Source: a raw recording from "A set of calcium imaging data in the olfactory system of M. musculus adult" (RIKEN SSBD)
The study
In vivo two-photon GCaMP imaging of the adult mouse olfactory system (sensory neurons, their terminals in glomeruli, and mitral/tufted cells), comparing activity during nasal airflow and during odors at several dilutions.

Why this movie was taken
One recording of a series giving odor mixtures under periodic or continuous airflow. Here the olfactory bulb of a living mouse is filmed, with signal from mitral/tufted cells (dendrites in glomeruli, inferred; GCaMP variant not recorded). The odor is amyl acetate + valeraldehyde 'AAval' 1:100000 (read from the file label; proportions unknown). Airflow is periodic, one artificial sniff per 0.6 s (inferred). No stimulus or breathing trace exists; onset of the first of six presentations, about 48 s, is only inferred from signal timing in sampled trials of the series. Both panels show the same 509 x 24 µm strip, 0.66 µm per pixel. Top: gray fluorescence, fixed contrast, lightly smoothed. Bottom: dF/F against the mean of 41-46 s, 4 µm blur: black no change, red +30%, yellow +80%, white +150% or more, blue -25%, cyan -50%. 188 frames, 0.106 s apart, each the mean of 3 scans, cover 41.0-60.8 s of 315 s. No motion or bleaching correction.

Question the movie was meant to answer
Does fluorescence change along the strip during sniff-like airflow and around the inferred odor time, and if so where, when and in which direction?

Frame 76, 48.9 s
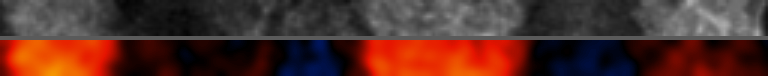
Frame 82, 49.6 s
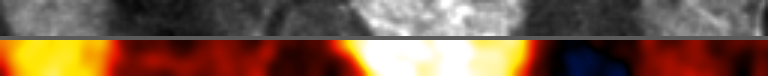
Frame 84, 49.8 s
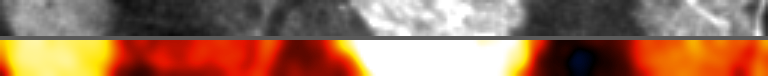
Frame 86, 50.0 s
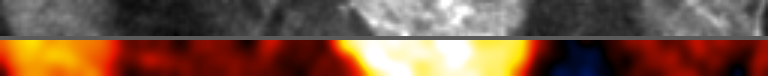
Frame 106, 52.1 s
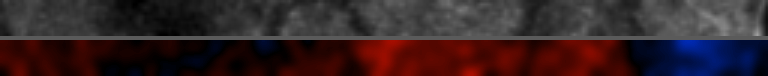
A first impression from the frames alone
One sniff response is erased right after the odor bursts, in a single glomerulus. These tufts fall from a burst of about 48% to 10-20% below their mean and stay there from about 50.1 to 50.9 s, with no airflow peak near 50.5 s. The kymograph shows one unbroken low block where low and high frames otherwise alternate every 0.6 s. At 50.5 s the dip stops near the glomerular border, while the middle glomerulus is still about 30% up and the gap is slightly up. Candidate causes are feedback inhibition by periglomerular cells, lateral inhibition from the still-active middle glomerulus, afterhyperpolarization, or receptor adaptation that also removes the airflow response. The dip lasts while the middle glomerulus is still clearing and ends about when that clears, so lateral inhibition is worth testing. That link is my inference.

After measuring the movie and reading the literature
Odor-excited glomeruli briefly lose their airflow response
In two recordings of one strip of a mouse olfactory bulb, places strongly excited by a brief odor responded weakly to the next one to three puffs of air, while a region that barely responded to the odor kept its response to air; the cause was not tested.

First the limits. No test of cause can be run: there is no input recording, blocker or calcium-insensitive marker. Only the first of six presentations is present, and all movies show one strip.

Each artificial sniff brightens and dims these glomeruli every 0.6 s. In the strand-bearing end glomerulus, two odor bursts (+71%, +47%) are followed by eight frames at -10 to -21% and a nearly missing sniff response. Its fitted gain is 0.24 against 0.97±0.09 in quiet windows (minimum 0.81), and the method recovers injected losses correctly. The response returns one cycle later. The first reader saw a real event.

It is not confined to that glomerulus. The left glomerulus loses its sniff response for longer: gain 0.15, 0.21, 0.46 in windows 0.6 s apart in this movie, and -0.25, 0.25, 0.04 in the other periodic-airflow movie. Simulated full sniffs under odor tails read 0.96, so an exponential tail does not produce this, although the first value in each series sits on a large real tail. The strand loss also repeats, but partially (0.55). The gap region, barely excited by odor, keeps its response in both movies (1.48, 0.90), so its apparent enhancement is not repeated. The small and shoulder regions are normal in the first movie and reduced in the second.

Losses follow a region's own odor excitation better than distance from the middle glomerulus: the left one, with larger bursts, recovers later, and the spared gap lies between the middle and strand glomeruli. I therefore favour adaptation of a glomerulus's own input or feedback within it, as inference. The rule is imperfect: shoulder bursts are equal in both movies but its gains differ (0.81, 0.57), and the ordering weakens one cycle later. Lateral inhibition retains one point in favour, the larger middle residual in the stronger case (36% against 15%). Continuous airflow leaves only a small undershoot, but cannot test the lost cycle.

Processing is unlikely to create the event. Averaging three scans leaves over five samples per sniff, the 4 µm blur is far smaller than a glomerulus, and the undecoded gray panel gives the same gain (0.26). A fixed 41-46 s reference can shift the level, not remove a cycle. There is no in-plane motion or repeated frame. One check went against me: texture is too faint for its brightness in two sampled dip frames, so a depth contribution is not excluded.

The nearest opened paper, PMC6397952, shows one-sniff history dependence for odor concentration. What remains is loss of the odor-free airflow response after odor, compared between glomeruli. The source paper was not found.

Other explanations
1. Lateral inhibition from the middle glomerulus (about 12%). For: middle residual in the missing cycle is 36% (main) and 14.7% (VALaa), in line with the strand loss. Against: the gap region lying between is spared in 2 of 2; the left glomerulus is still impaired after the middle has cleared; the small and shoulder regions lose more in the movie with the smaller residual (0.67 and 0.57 against 1.01 and 0.81).
2. Intrinsic afterhyperpolarization (about 10%). For: follows own bursts. Against: little undershoot under continuous air despite bursts of 58 and 41%.
3. Indicator nonlinearity or odor-tail interference (about 8%). For: left and middle fits sit on large tails, and saturation could damp small signals. Against: the strand signal is below, not above, its reference; simulated exponential tails do not reduce gain; left remains low at +1.2 s.
4. Depth shift or optics (about 7%, raised after). For: texture is 3-4 SD too faint in two sampled dip frames. Against: texture near normal at 50.67 s while still dim, no in-plane shift, neighbour spared, partial repeat in a second movie. Silenced fine structures could also lower texture.
5. Missed or altered air pulse (about 3%). Against: gap and small regions respond in the same cycle in main.

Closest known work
Nearest: PMC6397952 (passages opened). Mitral/tufted spiking on a sniff depends on the previous sniff's odor concentration; nearly all concentration-change responses fall with a step down, and history-dependent adaptation is proposed. Same: one-sniff history dependence. Left as new: the response lost here is to odor-free airflow, with its spread and recovery compared between neighbouring glomeruli in 2 movies.
PMC8059884 (passages opened): suppressed mitral/tufted calcium mostly accompanies reduced glutamate input; input adaptation discussed. Differs: no lost airflow cycle.
PMC6597857 (passages opened): some superficial tufted cells respond to clean air; transients after odor attributed to incomplete clearance. Differs: 0.25 Hz inhalation, opposite sign.
PMC5719977 (passages opened): adaptation to background odor changes later odor responses. Differs: long backgrounds, odor test.
PMC3610170 (passages opened): odor signal modelled as summed, habituating sniff responses. Differs: no odor-free cycle after odor.
PMC6367436 (abstract only): lateral inhibition from a few unorganized glomeruli. PMC8474650 (abstract only): bulb contributes to odor adaptation.

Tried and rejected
My first version said left could not be read and accepted 'single glomerulus' for main; a check overturns this. 'Bigger bursts, bigger loss' is narrowed: shoulder goes against it. Gap enhancement failed to repeat (1.48 in main, 0.90 in VALaa). Injection test in a check was wrong (template refitted to the rescaled trace) and was redone in a check. Middle glomerulus excluded in the first cycle (clipped at +150%). Motion script failed in a check, rerun; one failed registration in the left region not used. Gray-panel dF/F not used for absolute values because display black inflates it. The additive prediction from continuous-air movies overpredicts the strand signal by 6.5-11.9 points in main and 3.4-8.3 in VALaa, but odor timing differs.

